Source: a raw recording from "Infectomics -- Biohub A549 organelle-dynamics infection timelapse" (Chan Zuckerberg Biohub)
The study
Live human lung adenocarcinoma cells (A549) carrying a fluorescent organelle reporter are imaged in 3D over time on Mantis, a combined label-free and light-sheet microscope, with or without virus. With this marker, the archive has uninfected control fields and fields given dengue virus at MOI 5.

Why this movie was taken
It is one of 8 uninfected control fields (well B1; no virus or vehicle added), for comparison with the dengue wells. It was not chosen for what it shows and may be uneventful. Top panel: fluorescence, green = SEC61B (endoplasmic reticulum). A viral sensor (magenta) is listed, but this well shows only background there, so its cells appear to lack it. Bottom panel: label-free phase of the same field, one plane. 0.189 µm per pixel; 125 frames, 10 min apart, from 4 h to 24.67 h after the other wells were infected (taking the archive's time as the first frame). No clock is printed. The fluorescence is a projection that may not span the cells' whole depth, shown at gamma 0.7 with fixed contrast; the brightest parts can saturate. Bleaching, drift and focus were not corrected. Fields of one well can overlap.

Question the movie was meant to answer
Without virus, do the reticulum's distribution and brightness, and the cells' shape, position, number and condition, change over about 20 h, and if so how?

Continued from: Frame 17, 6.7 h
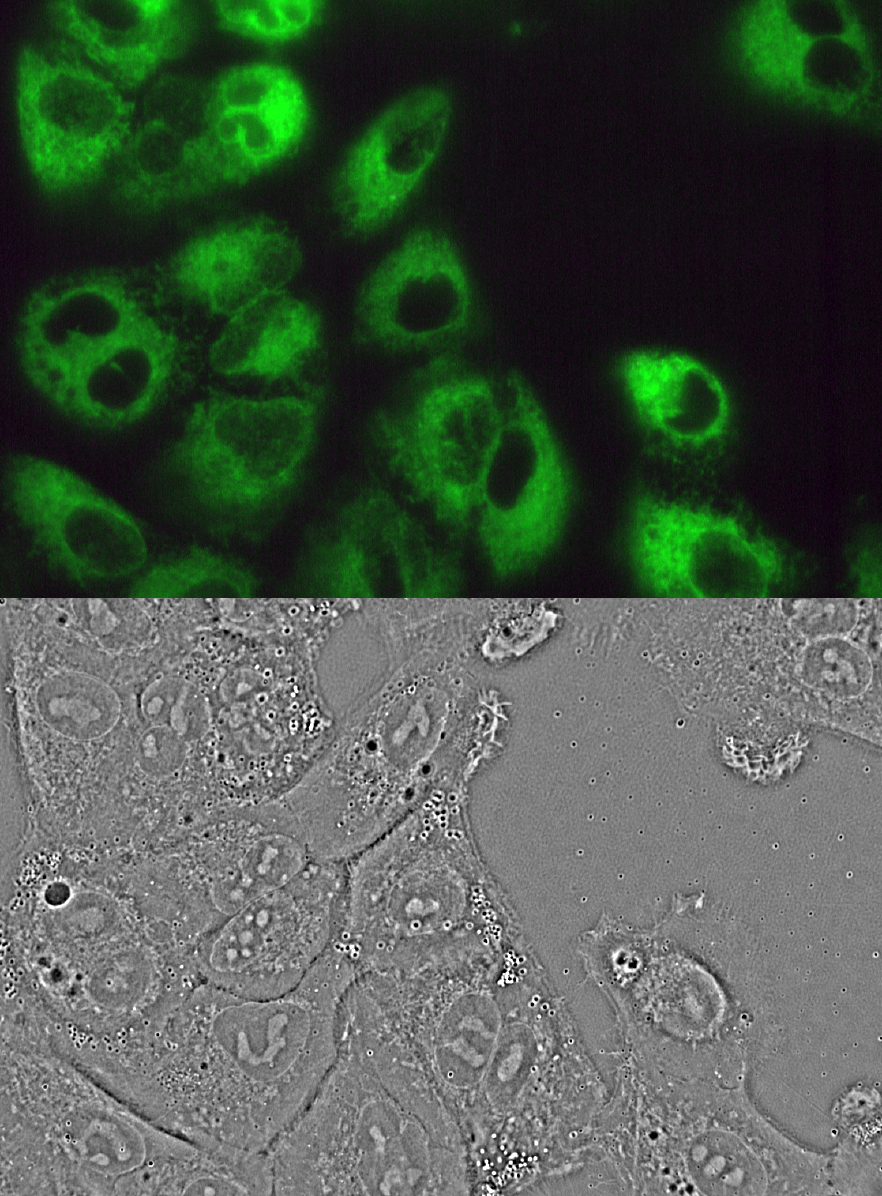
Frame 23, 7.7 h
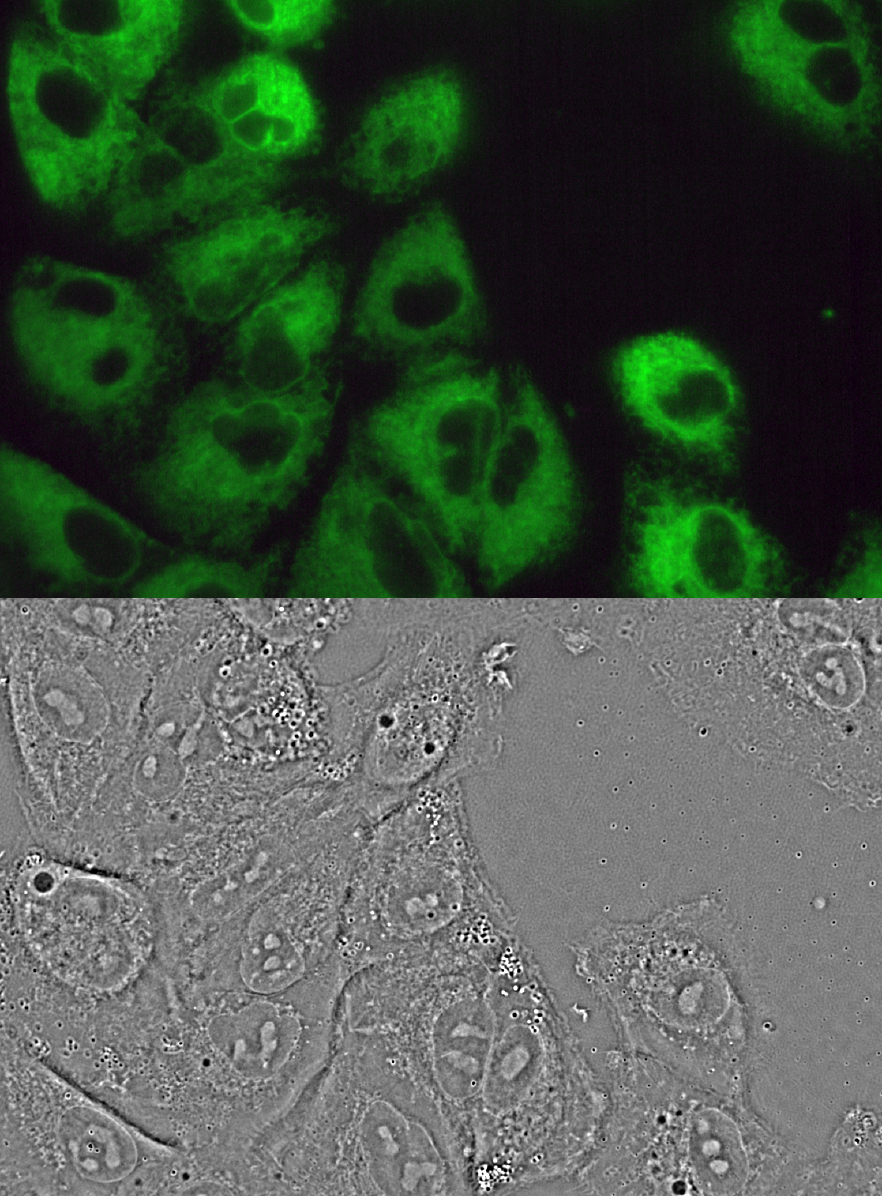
The migrating cell switches from an elongated shape to a compact one. Its trailing ER shortens toward the nucleus from 7.0 h, while its ruffles flatten into a broad lamella by 7.3 to 7.5 h before a small fold returns. By 7.7 h SEC61B partly covers the nucleus, so ER may now lie over it, although focus could contribute.

The daughters move out of their face-to-face pose. The lower nucleus shifts away from the dense ER, which stays at one end of the cell, and the upper daughter spreads. The lower nucleus now shows about three nucleoli, fewer than before, consistent with nucleolar fusion.

The binucleate cell draws in its margin and thickens, with a sharp phase rim by 7.7 h and less distinct nucleoli. This may be early mitotic rounding, but both ER-bounded nuclear areas persist, so simple contraction is equally possible. Its large vacuole remains.

The isolated cell's vacuole cluster disperses by 7.0 h, and its ER then spreads more evenly around the nucleus. No division or death is visible.

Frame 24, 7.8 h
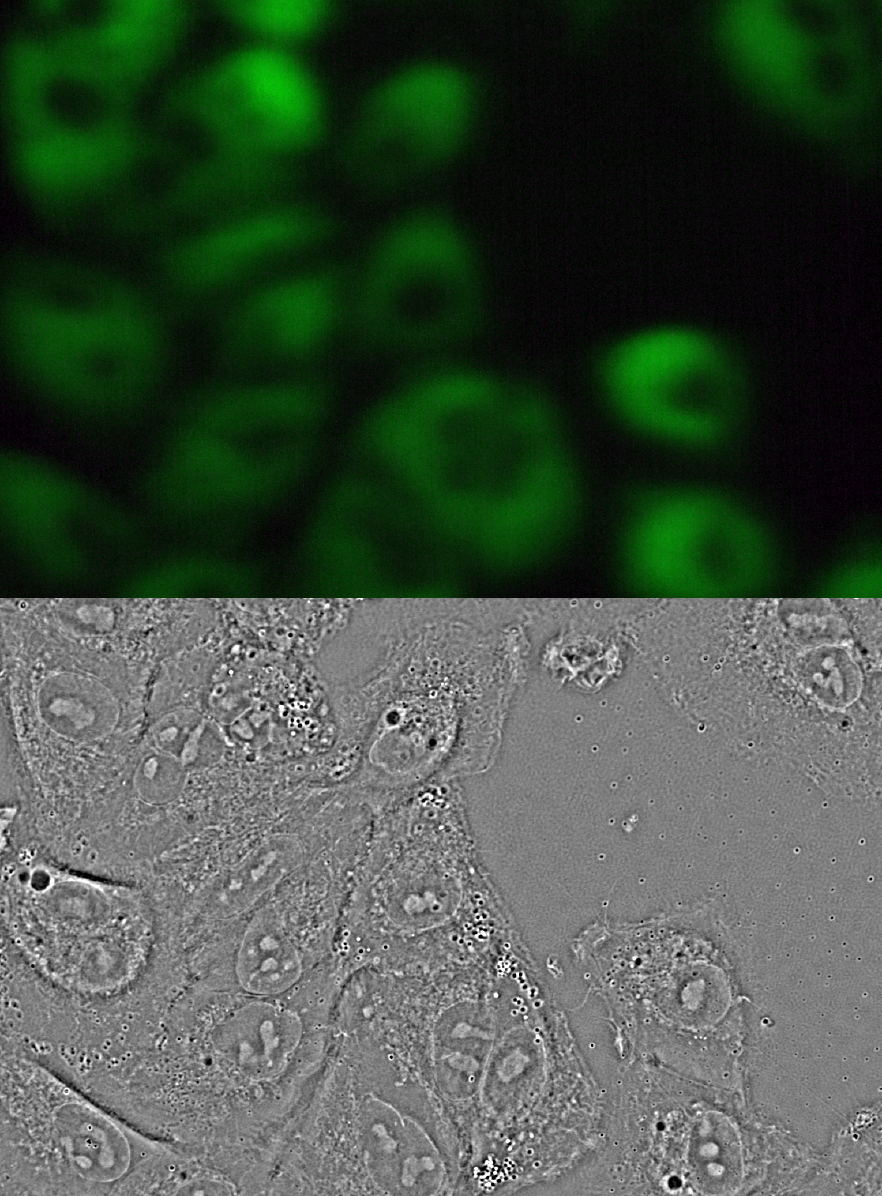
The cells keep their architecture while their free edges stay active. SEC61B loses its tubules and nuclear rims in every cell at once, but phase still shows intact nuclei and nucleoli, so this is fluorescence defocus, not ER collapse or reporter loss; ER organization cannot be judged here.

The migrating cell pushes its lamella further over the open substrate and raises a long fold along that margin, replacing the small compact fold seen at 7.7 h. This suits renewed actin-driven protrusion with part of the edge lifting off. One large vacuole remains beside its nucleus, while the second appears smaller. A larger crumpled fold also rises nearby, possibly from the upper-right cell's edge, although its attachment is unclear.

The binucleate cell stays compact, but both nuclear outlines and bodies resembling nucleoli are now easier to make out, weakening the earlier suggestion of mitotic entry and favouring contraction in interphase. No division or death is visible.

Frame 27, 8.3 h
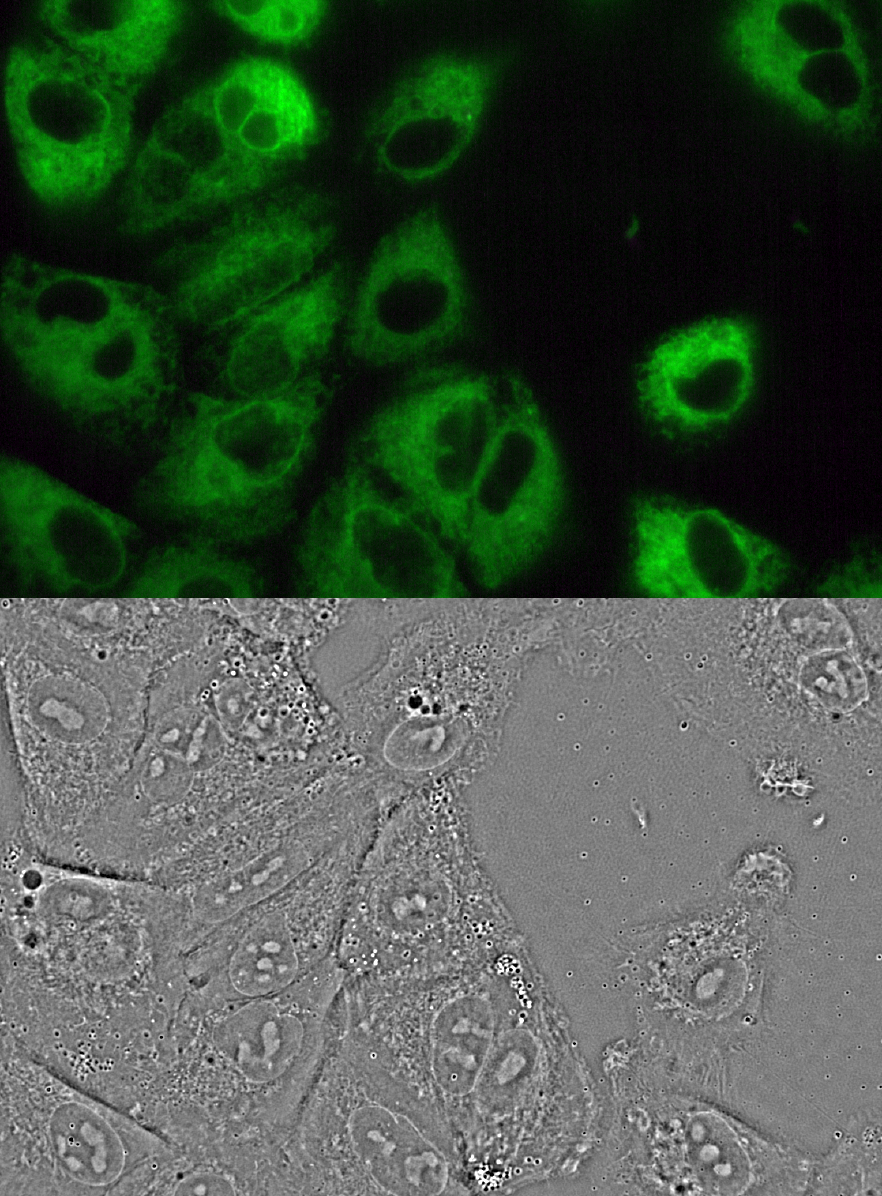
The isolated cell is repolarizing. Until 8.0 h it keeps a ruffled lamella toward the sheet, but by 8.2 h that side has drawn in, leaving fine, probably retraction fibres, while a large fold rises on the opposite upper corner and becomes a compact ruffled knob by 8.3 h. Its nucleus and ER shift the same way, and SEC61B-positive ER now fills that corner. Relocated actin assembly, with contraction of the old front, would explain this order.

The migrating cell's ER is drawn toward its advancing side, most sharply at 8.2 h. Its lamella appears to meet that of the upper-right cell by 8.3 h, narrowing the open substrate. Several vacuoles now cluster beside its nucleus, some probably matching ER holes.

The binucleate cell respreads and loses its sharp rim, while SEC61B still encloses both nuclei, so its compaction was reversible contraction, not mitotic entry. Tubules and nuclear rims return everywhere at 8.0 h, confirming the defocus, but not the original brightness: in sharp frames SEC61B signal is only about half its 4.0 h level, with the network still intact, so photobleaching is more likely than loss of ER. No cell divides or dies.

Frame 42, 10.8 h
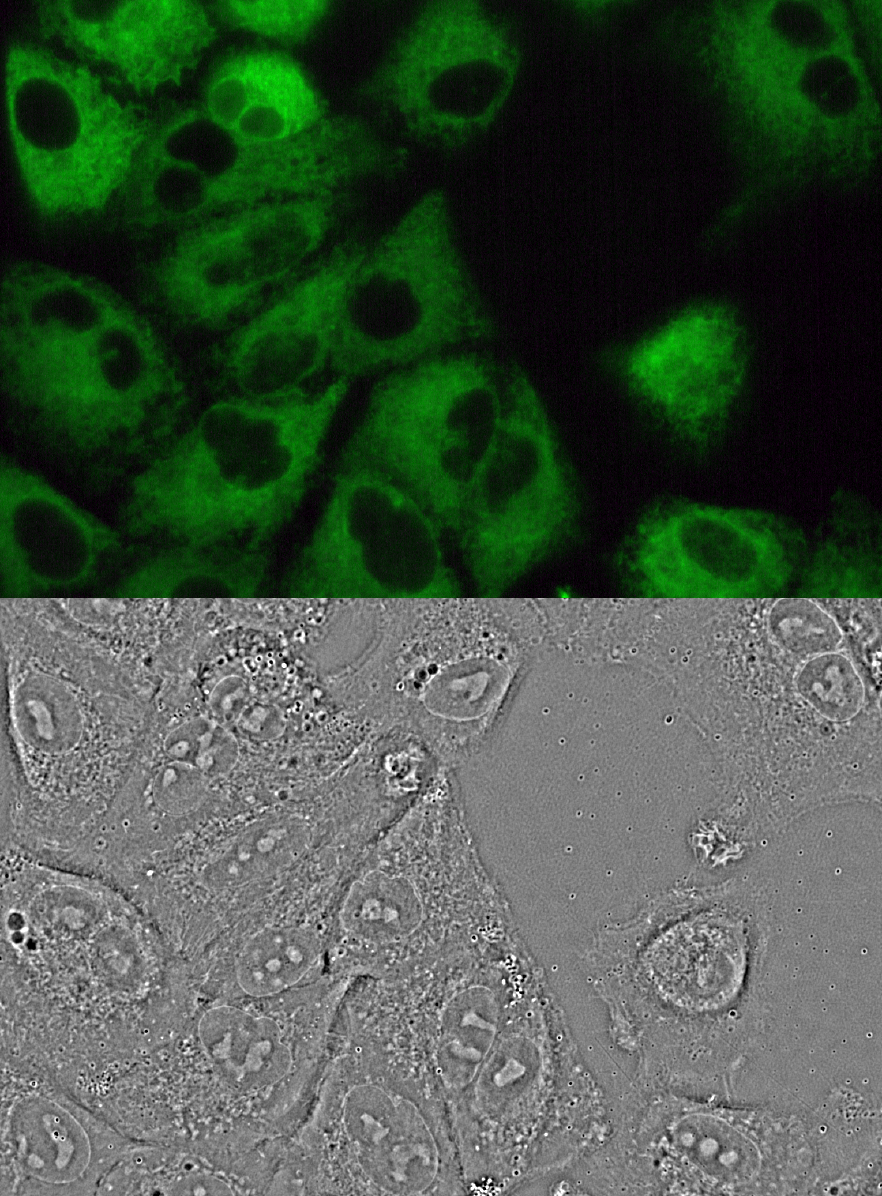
The isolated cell ends its travel toward the upper corner and gathers its body into a compact dome above a broad, flat lamella. SEC61B-positive ER progressively covers its nucleus from 9.7 h, and by 10.8 h phase shows a round, sharp-rimmed body with indistinct nucleoli. This could be early mitotic rounding, but the wide lamella remains spread and no chromosomes are seen; the binucleate cell, which rims up again here and keeps both nuclei, shows contraction alone can look similar.

The upper-right cell extends its lamella into the open space, and by 10.8 h a faint ER strand follows, consistent with ER trailing actin-driven protrusion. The migrating cell's nucleus moves up against its free edge, leaving the vacuoles behind, so its earlier ER-first polarity is lost.

The central cell's ER tapers to an apex, and the cell below gains deeper nuclear lobes, probably from cytoskeletal forces. The upper daughter's ER now rings an ER-poor, lobed nucleus. No division or death is visible.

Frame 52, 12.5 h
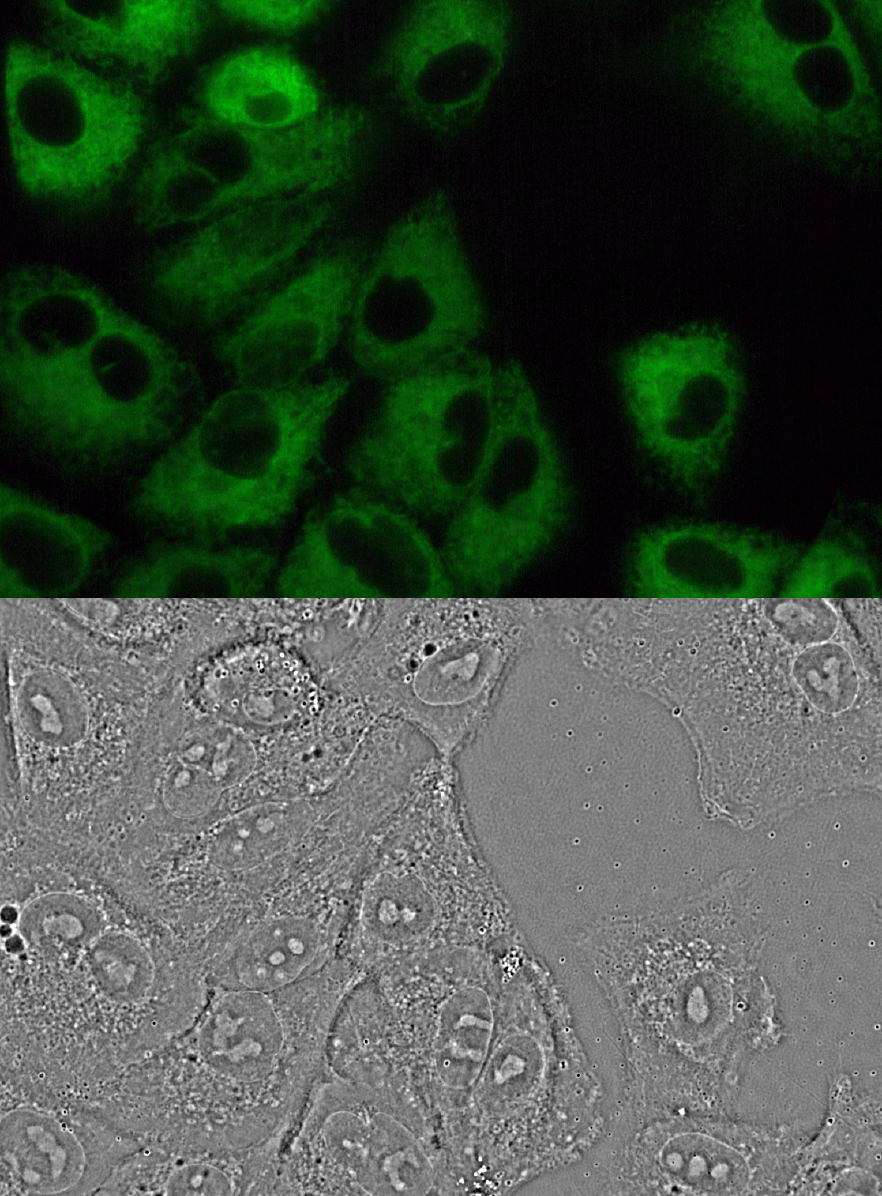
The isolated cell respreads in interphase, which rules out the mitotic entry considered at 10.8 h. Its dome lowers by 11.2 to 11.3 h, as SEC61B pulls aside from a round nucleus, and phase then shows a single large nucleolus. The ER stays mostly on the side toward the sheet. Its ruffles appear on the left, then the apex, then the right, and later reappear at other sites. Without a stable front, probably because actin assembly keeps switching sites, the cell moves little.

The upper-right cell loses its ruffled tip and the ER strand behind it, leaving a blunt, concave-sided lamella, so that extension was not sustained.

The bright, granule-rich cell now thickens: phase gains a sharp rim, and only one ER-poor compartment remains clear. A nucleolus is still visible, so contraction is as likely as early mitosis. The lowest nucleus in the sheet becomes deeply cleft. A neighbour extends an ER-filled wedge into the lower right corner by 12.0 h. No division or death is visible.

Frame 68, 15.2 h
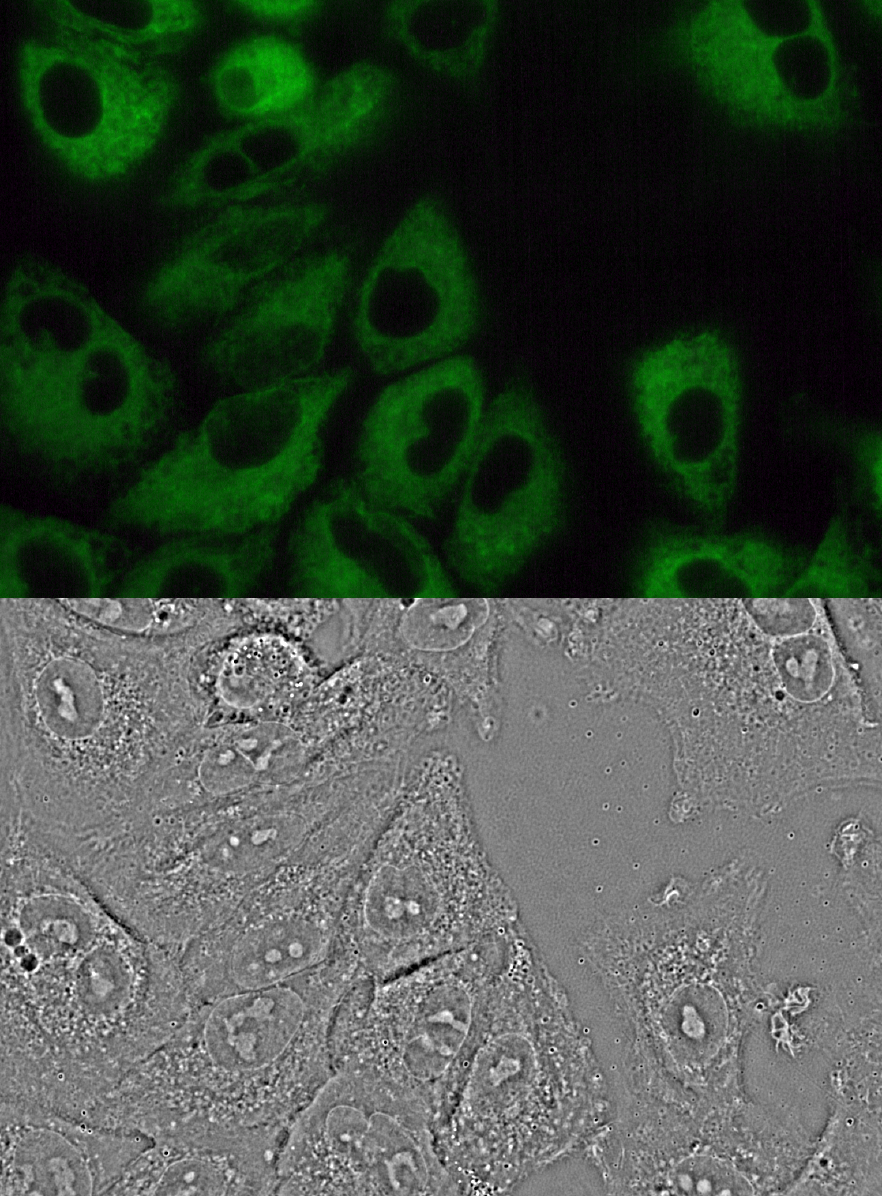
The sheet breaks one contact bordering the open space and refills the gap. The migrating cell and the central cell hold a junction that thins to a thread by 13.8 h, then part by 14.2 h. The migrating cell draws upward, leaving fine projections, while the central cell's apex rounds off, as expected when tension outlasts adhesion. The neighbouring cell with the bilobed nucleus pushes a granular, ruffled lamella into the vacated space, and by 15.2 h SEC61B fills much of it.

The bright, granule-rich cell stays rounded throughout, with an ER-bounded nuclear compartment and no visible chromosome plate. Since mitosis here earlier took under an hour, prolonged contraction or poor adhesion now fits better than division.

Below the central cell, a neighbour with a nucleus deeply indented by ER draws its reticulum into a more compact oval, and dark, steep borders open between it and the cells around it, suggesting contraction and thickening. The isolated cell raises ruffles at changing sites, while its ER elongates without much net travel. SEC61B signal is now little more than a third of its 4.0 h level in cells of every shape, so bleaching is likelier than ER loss. No division or death is visible.

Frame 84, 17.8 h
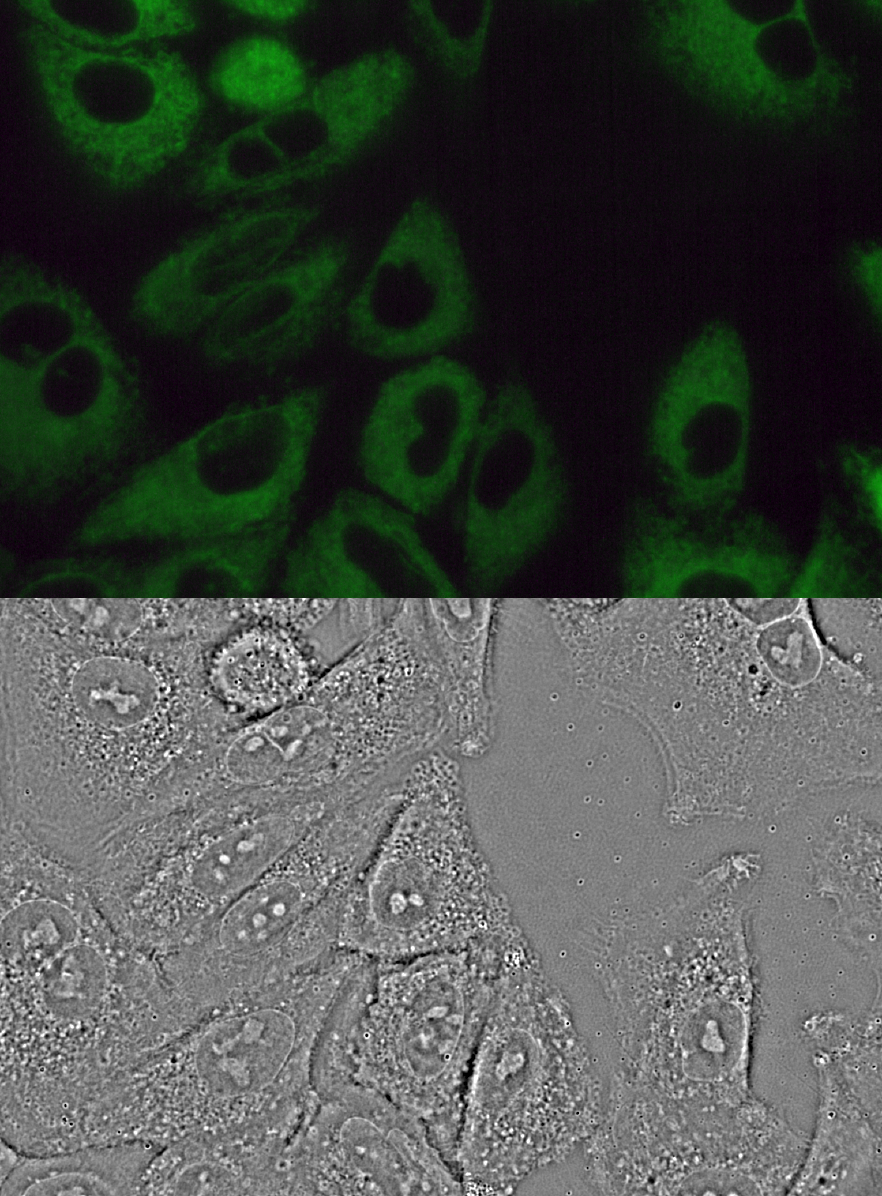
The isolated cell repolarizes into an elongated form. From 15.7 h its right flank becomes a straight, sharp edge, probably under contractile tension, and its nucleus ends up close against it. Actin-rich ruffles move among sites along the upper end, while the SEC61B-positive ER tapers toward the apex. A brightly SEC61B-positive neighbour meets this flank: straight fibres bridge the gap by 15.3 h, a process carrying a thin finger of ER is anchored there from 15.8 to 16.8 h, the ER draws back by 17.0 h and the process is gone by 17.2 h, so the contact lasted under two hours.

Within the sheet, the upper-left cell carries nucleus and ER rightward together. The two daughters, left of the central cell, lie parallel with elongated nuclei that SEC61B outlines more clearly than before. The cell with the indented nucleus stays a compact, thickened oval. The migrating cell narrows, its tip beside the central cell's apex.

The bright, granule-rich cell remains rounded without dividing, its nuclear compartment now obscured by ER signal. The binucleate cell shifts left, probably carrying its vacuoles out of view. Fluorescence detail is lost at 16.7 h and back by 16.8 h, indicating focus rather than ER loss.

